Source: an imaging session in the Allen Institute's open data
# A patch of motor cortex dims briefly when the water port it controls moves

A mouse was meant to earn water by activating one neuron in its motor cortex, whose activity pulled a water port towards its mouth in small steps. It did not learn. Two neurons were tried in turn, and 119 trials yielded seven drinks.

The failure is informative. The neurons' signals were so faint that flickers of measurement noise could have set off half or more of the port's steps. The mouse therefore received many small movements that it probably did not cause, and the surrounding cortex dimmed slightly for a few tenths of a second after them. The start of a trial also found these cells at their quietest. What strongly excited any of them was drinking, which drove three cells out of 21. One of the three was the second neuron put in charge of the port, so its clearest response came after the water it was supposed to earn.

## The circuit and the task

The cells lay 125 µm deep in the primary motor cortex of a three-month-old female mouse, at about the top of layer 2/3. This layer receives input from sensory cortex and thalamus, and passes its output down to layer 5, which commands movement. The mouse carried the red calcium indicator jRGECO1a, expressed mainly in excitatory neurons (Dana and colleagues, PLoS One, 2018). It had also been injected to label noradrenaline axons from the locus coeruleus, but the signals described here are taken to be from cortical cell bodies and say nothing direct about noradrenaline.

The experimenter picked 21 cells, which were imaged about 19 times a second. The logged laser wavelength, 920 nm, suits this indicator poorly, which may be why they were faint. Each signal includes some light from the surrounding mesh of axons and dendrites, the neuropil. Percentage changes below are relative to a cell's resting brightness, and ± gives a standard error.

Each trial began with the port withdrawing and a tone sounding. When the control neuron's brightness passed a threshold, the port could step 0.7 mm closer, about 0.12 s later. The brighter the neuron, the faster the steps came, and only a little over half of all crossings produced one. Nine steps within ten seconds counted as a success, and a lick then released water. The first control neuron had 33 trials over nearly seven minutes. After a short pause the second had 86 trials over 17 minutes.

In published work with this task, mice raise the control neuron's activity within tens of trials, while most of its neighbours change little (Daie and colleagues, bioRxiv, 2026). This mouse's earlier training is unknown. It behaved like a novice, or an animal that was not very thirsty: when the port arrived it took 0.3 to 7.1 s to lick it, and once it did not lick it at all.

## The cells fire rarely and mostly on their own

The typical cell produced 1.6 clear calcium transients a minute, and the busiest 2.5. A typical transient raised brightness by 60% and fell halfway back in about 0.2 s. These are probably bursts of spikes, since smaller events would have been lost in the noise. Two of the 21 cells were almost silent.

Outside drinking, pairs of cells had a median correlation of only 0.07, a figure that noise pushes down. Yet 94% of pairs were positively correlated, and the pairs that were closer partners in the first block tended to be so in the second (r = 0.47, or 0.35 allowing for brain motion). The patch behaved like a set of largely private, sparse signals riding on a weak common one. Shared input and shared neuropil probably both contribute to the common part.

## The port followed noise and resting brightness more than bursts

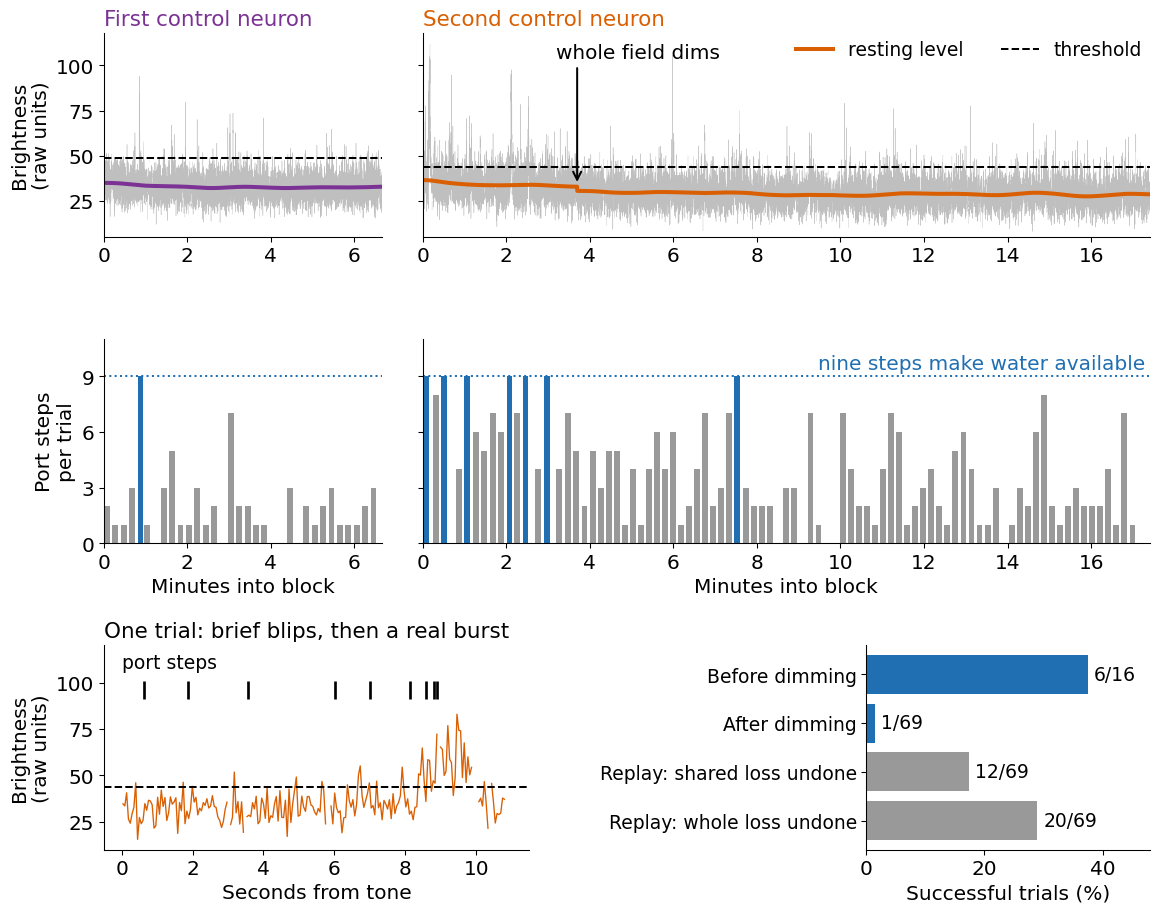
*Top: each control neuron against its threshold. Middle: the port's progress on every trial. Bottom: an example trial, and success in the second block, as observed (blue) and as replayed with the lost brightness restored (grey).*

The first control neuron completed the nine steps once in 33 trials, with one of its largest bursts. Its threshold stood 49% above its resting level, and it averaged two steps a trial.

The second neuron began with an easier threshold, 28% above rest. Its signal jittered by about 22% from one frame to the next, so it crossed often, and about four in five crossings lasted a single frame. Only 17% of its port steps coincided with a clear transient, compared with 48% for the first neuron. In its first 16 trials it averaged 7.0 steps and succeeded six times, three of them ending on a clear transient. Noise alone, added to the same resting level, would have supplied at least six of those steps and two to four of the successes.

Then, 3.7 minutes into the block, the whole field dimmed by about 10% within roughly two seconds and never recovered. With slower fading added, the threshold now stood on average 51% above rest. The neuron managed 3.1 steps a trial and succeeded once in the remaining 69 trials. At this harder threshold, as with the first neuron, simulated noise supplies only 40 to 75% of the steps, depending on the form it is given. The rest probably came from real activity, some of it too small to count as a transient.

The dimming looks like a cortex losing interest, but it was probably a shift in the measurement. Bright and dim cells lost similar absolute amounts. Their frame-to-frame noise stayed at 99% of its former variance, where a real loss of light should have cut it to about 90%. The focus did not jump. The experimenter shortened the wait between trials at about that moment, so something at the rig may have been disturbed.

A replay of the port's rule, which closely matches the real step counts (r = 0.95), shows what the dimming and the slower fading together cost. Restoring only the brightness that the neighbours also lost gives 12 successes in those 69 trials. Restoring the neuron's whole early resting level gives 20. Brightness is not quite the full explanation, because the early activity replayed at the late, dim level still succeeds in 3 of 16 trials.

## Neither control neuron gained activity

Leaving drinking aside, the second neuron produced 2.6 transients a minute before it had control, about 2 in its first minutes of control and 1.7 afterwards. With so few events, these rates cannot be told apart. Its average level during trials barely changed, staying about 1 to 2% above rest. The first neuron did not rise across its own block either.

The likely reason for the lack of learning is that the circuit had almost nothing to learn from. Reward-driven plasticity is thought to strengthen whatever activity has just preceded a good outcome. Here good outcomes were rare, most steps came without a clear burst, and the mouse's slow licking put a median of 2.6 s between success and water.

## A step of the port briefly dims the neighbours

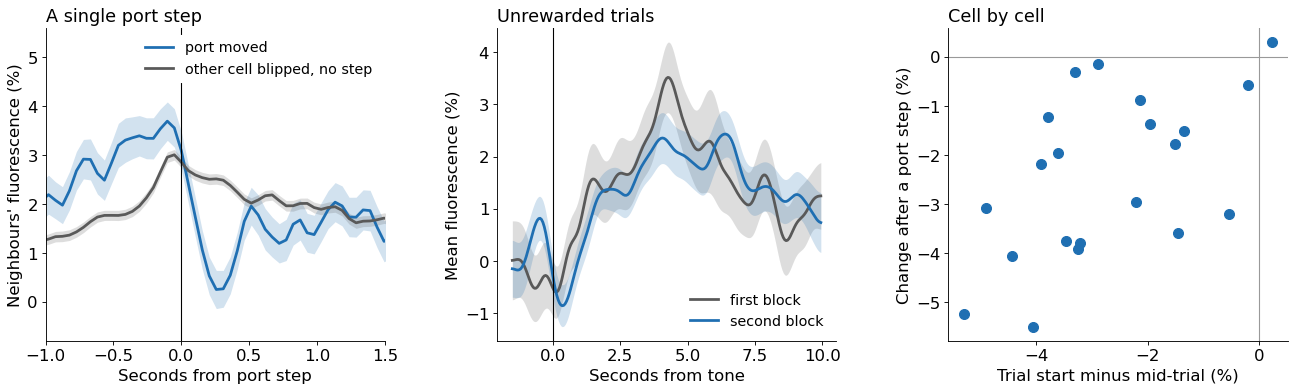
*Left: the control neuron's neighbours around a port step, and around a similar blip in a cell that had no control over the port. Middle: the population through unrewarded trials. Right: each dot is one cell. Shading shows standard errors.*

In unrewarded trials, 168 steps came at least a second after the previous one and clear of the trial's start and end. Between 0.1 and 0.45 s after these steps, the control neuron's neighbours were 2.3 ± 0.4% dimmer than they had been beforehand (1.8% if steps near the start and end are included). The fall began within about 0.1 s, was deepest near 0.26 s, and had largely passed by half a second. Twenty of the 21 cells moved downwards. The dip appeared under both control neurons and was still present in the last minutes of the session.

Steps tend to happen when the whole field is slightly bright, and about half of the fall was a return from that raised level. The field went on to 1.4 ± 0.3% below its usual brightness for that point in a trial. When the control neuron came just short of threshold and the port stayed still, its neighbours did not dip (+0.4%). Nor did they when some other cell gave a similar blip (+0.7%). Compared at the same starting brightness, real steps left the field about 2 percentage points lower than either kind of false alarm. The dip goes with the movement of the port.

Brain displacement was no greater after steps than before them. The cells that dipped most were also not the ones that dimmed most when the brain visibly shifted (rank correlation 0.17), though each cell's own dip is only roughly known. Motion was measured only once a second, so a brief jolt cannot be excluded. Clear transients were somewhat rarer after steps, but too few to confirm that the cell bodies themselves fired less. Much of the dip could be in the neuropil.

Other work offers a mechanism. In the published version of this task, a pole on the port lets the mouse follow its approach with its whiskers. In the whisker part of motor cortex, an artificially evoked volley from sensory cortex causes brief excitation followed by inhibition. Layer 2/3 cells there also hyperpolarise when whisking starts, with about half reducing their firing and very few increasing it (Sreenivasan and colleagues, Neuron, 2016). A step that the mouse hears or feels could recruit local inhibitory neurons in either way, directly or by prompting a twitch.

If so, the feedback in this task is not neutral. Each step would briefly damp the patch of cortex that has to produce the next one. That consequence is a guess, and it would need testing with steps delivered independently of the neuron.

## The start of a trial is the quietest moment

A trial's opening tone might be expected to rouse motor cortex. Across 98 unrewarded trials, these cells were instead at their lowest about 0.2 s after it. They then climbed to a broad peak near four seconds and sagged towards the end of the trial, dropping about another 1% when time ran out. In the second block they recovered between trials and fell again, by 1.8 ± 0.6%, as the port withdrew and the tone sounded. In the first block they were already low and barely fell further, so the low point is not simply a response to those events.

The middle of the trial, from three to seven seconds, was 2.7 ± 0.4% brighter than the first second. Twenty cells shared this direction, and 14 showed it individually beyond what shuffled timing gives. The overall time course repeated between the two blocks (r = 0.88) and was present in trials where the port barely moved. Here the cell bodies' own bursts agreed: transients occurred at 1.0 per cell per minute in the first second and 1.7 in mid-trial (p = 0.003).

The cells most lowered at trial start tended to be those most lowered by single steps (rank correlation 0.53). One suppressive process, engaged by both events, could explain this.

Body movement is a serious rival in this case. Bouts of brain motion dimmed the field by 2.5% on their own, and they dimmed much the same cells as the trial start did (0.72). On the other hand, measured displacement was no larger at trial start than in mid-trial, and 2.1 of the 2.7 percentage points remained after allowing for motion. One guess is that the mouse stirred between trials, too slightly to shift the brain, and that this layer quietened as it did so. No record of its body movements was available, and an optical contribution remains possible.

## Drinking excites three cells

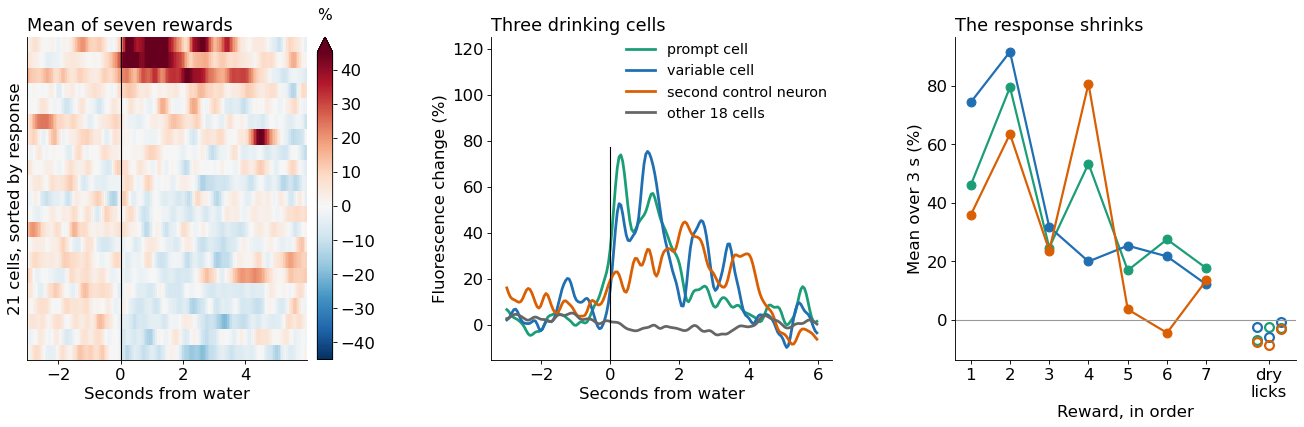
*Left and middle: responses to the seven rewards. Right: the three drinking cells on each reward, and on three bouts of licking that brought no water.*

Against these changes of a few percent, the response to water was very large. Over the three seconds after delivery, three cells averaged 40%, 38% and 31% above rest (each p < 0.001 against randomly chosen moments). A fourth, otherwise almost silent, rose by 6%. Five cells dimmed reliably, by 4 to 8%.

The three had different characters. A prompt cell peaked 0.3 s after the rewarded lick, and on all seven occasions its first second ranked in the top 3% of its activity. A variable cell was as strong on average, but its peak came anywhere from 0.3 to 2.7 s after the water. The second control neuron was slowest, with an average peak near two seconds and activity lasting to about four.

That neuron already responded to the single reward of the first block, before it controlled anything. Its drinking response was therefore not a product of being given control in this session. It averaged 31% above rest while the mouse drank and only 1 to 2% during trials, when its activity could have earned something.

The prompt and variable cells were the most correlated pair in the field in both blocks, at 0.31. Without the 4% of the session surrounding rewards, that fell to 0.16 and 0.10. They seem to be joined mainly by an input that arrives during drinking, and go largely separate ways otherwise.

The brain was displaced about three times as much as usual during drinking, but this is an unlikely source of the excitation. In 39 bouts of comparable motion away from rewards, none of the three cells brightened on average. The falls are less secure, because motion without water dimmed the same five cells by about half as much as drinking did.

Among the other 18 cells, those that fell most during drinking were also those lowest at trial start (rank correlation 0.65). Local inhibition could turn down the same cells at events of several kinds. But the same pattern would arise if those cells were the most sensitive to movement of the brain, or simply had more background firing and so further to fall.

## The drinking response shrinks with repetition

Together, the three cells averaged 65% above rest on the first two rewards and 15% on the last three (rank correlation with reward order about −0.9). Six of the seven rewards came before the field dimmed, so the dimming cannot explain the decline. The second control neuron responded clearly to the first four rewards and only weakly or not at all afterwards.

One reading is that the cells signal something about the outcome that fades as it becomes familiar. In its favour, three short bouts of licking that brought no water excited none of them, though these held just one to five licks.

The other reading is that they follow the tongue and jaw. Neurons tuned to licking are well documented in the tongue and jaw region of motor cortex (Mayrhofer and colleagues, Neuron, 2019). The mouse kept licking for longer after its first two rewards, with 16 licks recorded in three seconds against 8 to 11 after later ones. On one reward the prompt cell also rose well before the tongue made contact, as a movement signal would.

Yet the number of licks does not account for the decline. In the first 1.5 s the mouse licked about as often on the last three rewards as on the first two, while the response in that time was less than a third as large. The fourth reward drew the fewest licks and one of the larger responses. The force of licking was not measured, and seven rewards, with a trend noticed only after the fact, cannot decide between the two readings.

## What this session adds

These are 21 hand-picked cells in one mouse on one day. They show superficial motor cortex in a task it had not mastered: firing sparsely, dimming slightly around trial starts and after port steps, and responding strongly in a few cells during drinking. They also show that success in a single-neuron interface can fall from 38% of trials to 1% with no clear change in the neuron's bursting. The observation most worth repeating is the dip after a step, because it suggests that the feedback meant to teach a neuron may also act on the circuit around it.

